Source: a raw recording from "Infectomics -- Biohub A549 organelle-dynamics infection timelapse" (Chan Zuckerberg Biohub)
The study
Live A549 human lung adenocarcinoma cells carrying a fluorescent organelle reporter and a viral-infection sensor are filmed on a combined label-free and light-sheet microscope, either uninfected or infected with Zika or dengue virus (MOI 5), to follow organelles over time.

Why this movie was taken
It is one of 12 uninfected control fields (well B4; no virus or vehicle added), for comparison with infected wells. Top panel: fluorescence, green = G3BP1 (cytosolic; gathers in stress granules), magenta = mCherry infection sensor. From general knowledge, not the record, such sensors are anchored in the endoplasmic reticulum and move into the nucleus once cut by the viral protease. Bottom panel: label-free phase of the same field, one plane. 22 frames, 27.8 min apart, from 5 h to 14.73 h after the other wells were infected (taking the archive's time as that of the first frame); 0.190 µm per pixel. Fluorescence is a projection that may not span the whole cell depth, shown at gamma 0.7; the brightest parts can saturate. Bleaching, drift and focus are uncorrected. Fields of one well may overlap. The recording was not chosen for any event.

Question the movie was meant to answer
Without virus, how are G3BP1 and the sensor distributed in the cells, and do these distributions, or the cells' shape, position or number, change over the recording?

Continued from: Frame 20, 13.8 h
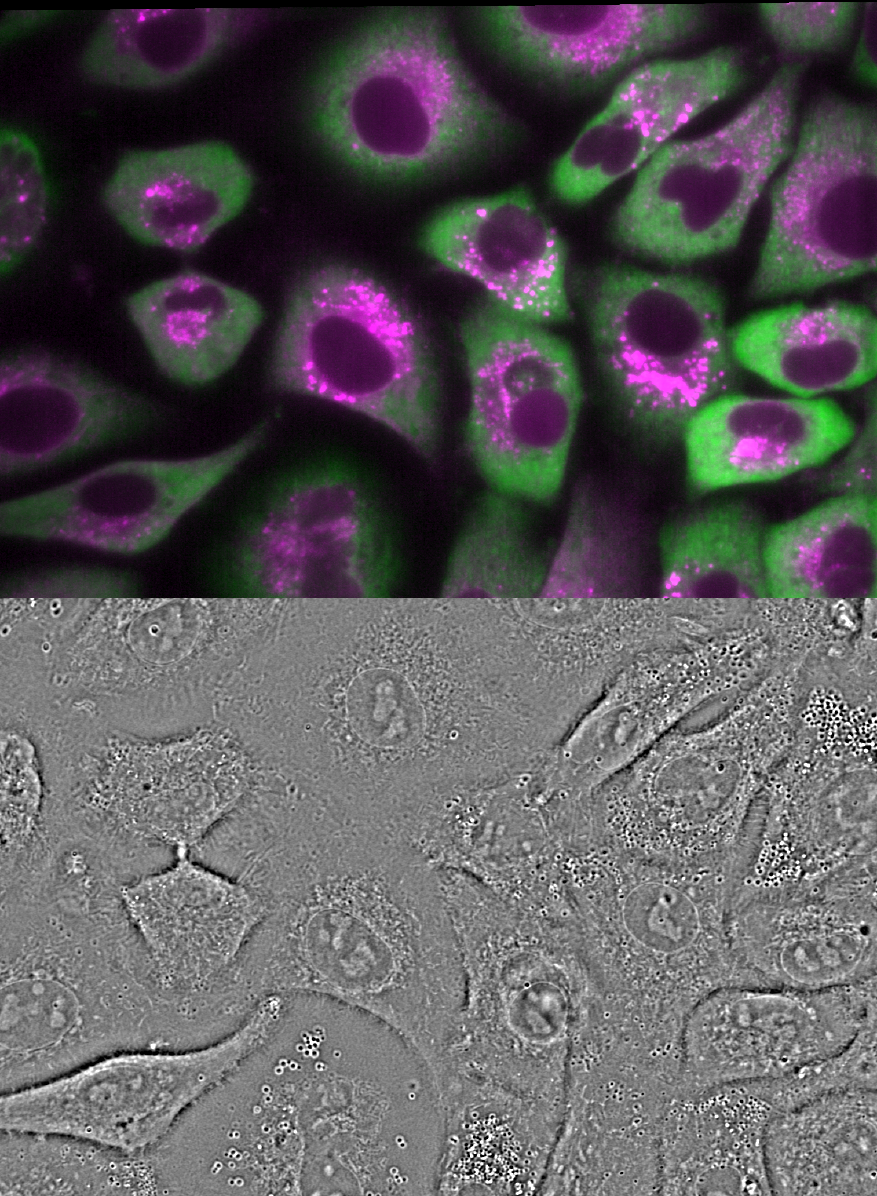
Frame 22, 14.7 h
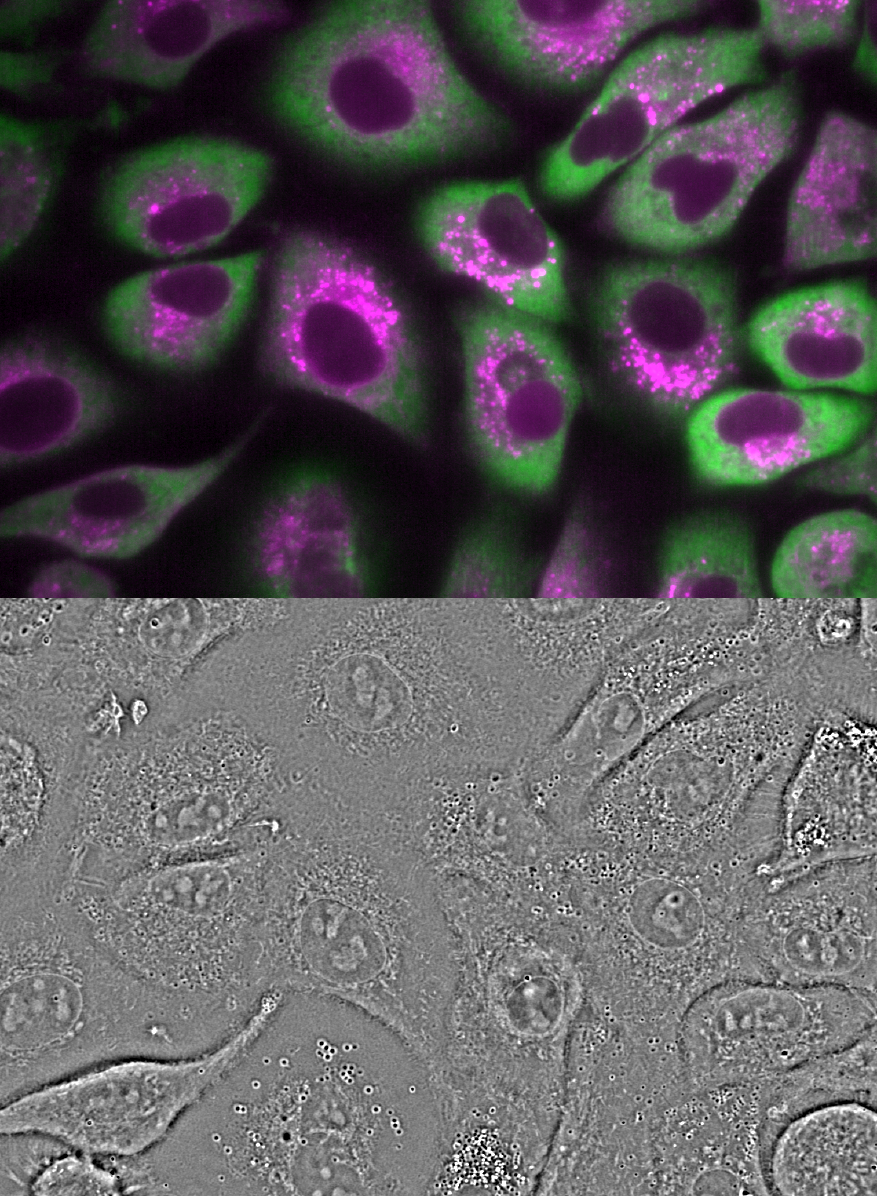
The proliferative wave continues: one pair returns to interphase while more cells round up. The third division's daughters flatten, enlarge their nuclei and regain distinct nucleoli, so ribosome production has probably resumed. Their thin bridge gives way to a broad, close border, though whether abscission is complete is unclear. Their puncta now sit almost wholly on the nuclear side facing away from the sister, as do those of the central cell's daughters, so the bias has strengthened since division.

The droplet-filled neighbour of the notched cell still has a clear nucleus at 14.3 h. By 14.7 h it has contracted and G3BP1 pervades the former nuclear area, probably in prometaphase. The cell beyond the G3BP1-rich daughters also rounds and loses its nuclear outline. A third, mostly out of view, has pulled in on retraction fibres by 14.3 h and shows marginal spikes or blebs at 14.7 h, so its fate is uncertain.

The compact G3BP1 spot in the central cell's upper daughter persists, about twice as bright as its surroundings. Other cells show no clear stress granules, and no intact nucleus fills with sensor. This uninfected baseline is therefore motile and increasingly mitotic, and rounding or lost nuclear boundaries alone should not be read as infection.

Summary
These A549 cells form a loose sheet whose cytoskeleton moves nuclei and vesicles, while G3BP1 stays dissolved in the cytosol, as expected when translation is not arrested. From 5.0 to 10.6 h the cells crawl and reshape without dividing. The edge cell's nucleus advances about 36 µm into free space behind its sensor puncta, then slows, and two neighbours close the gap between them by 10.6 h.

Division then dominates. The central cell loses its nuclear boundary by 11.5 h and divides by 12.4 h, as does the G3BP1-rich neighbour, whose daughters bleb briefly. The isolated droplet-rich cell shows a probable metaphase plate at 13.3 h and has daughters by 13.8 h. The daughters spread, rebuild nuclei that exclude G3BP1 and inherit puncta, which end up mainly on the side away from the sister. By 14.7 h two more cells are probably entering mitosis, and a third rounds with uncertain fate. The early rounded cell respreads, and I see no clear death.

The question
The movie answers this clearly for visible distributions in one field, and partly for signal levels and cell number. G3BP1 stays diffuse and outside intact nuclei, without clear stress granules apart from one small bright spot in a daughter cell from 13.3 h. The sensor remains mostly in perinuclear puncta, with faint nuclear signal and no nuclear filling (5.0, 7.8, 10.6, 14.7 h). Both patterns change mainly at mitosis, when G3BP1 enters the former nuclear area (11.5 h), then recover (12.9 and 13.8 h). Shape and position change throughout, and three divisions add three cells, though cells crossing the margins prevent a full count. In a dengue field of the same experiment, several nuclei fill with sensor and a few cells carry many bright G3BP1 granules by 14.7 h, so both readouts can respond and their near absence here is informative. Small granules remain untested, as do slow brightness trends, because the recorded background drops at 11.0 h.

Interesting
1. Divisions cluster late in this field: none is complete before 11.5 h, then three finish by 13.8 h and more cells round. Another control field of the same well divides both early (about 6.4 and 8.7 h) and late (about 12.9 and 14.3 h), so chance in a small field is more likely than synchrony. Confidence is high for the timing here, low for the cause. Count mitoses across all control fields and add a FUCCI cell-cycle reporter.

2. A deep nuclear notch persists away from the sensor puncta. The notched cell keeps it for nearly 10 h, about 2-3 µm deep, facing the G3BP1-rich cytoplasm, with only a shallow hollow toward the puncta. The central cell's upper daughter also gains nuclear indentations by 13.8 h, the clearest away from its puncta. Pressure from a centrosome among the puncta therefore explains the deep notches poorly; weak lamina or actin cables might. Confidence is high for the placement in the notched cell, low for the mechanism. Label centrosomes, actin and lamin, then depolymerise each filament system.

3. Refractile droplets become less prominent in the isolated droplet-rich cell before division, and remain sparse in its daughters, while another cell keeps a dense cluster. The cell might consume lipid or secrete lamellar bodies, but single-plane focus could contribute. Confidence is low. Use a lipid dye, a lamellar-body marker and phase stacks.

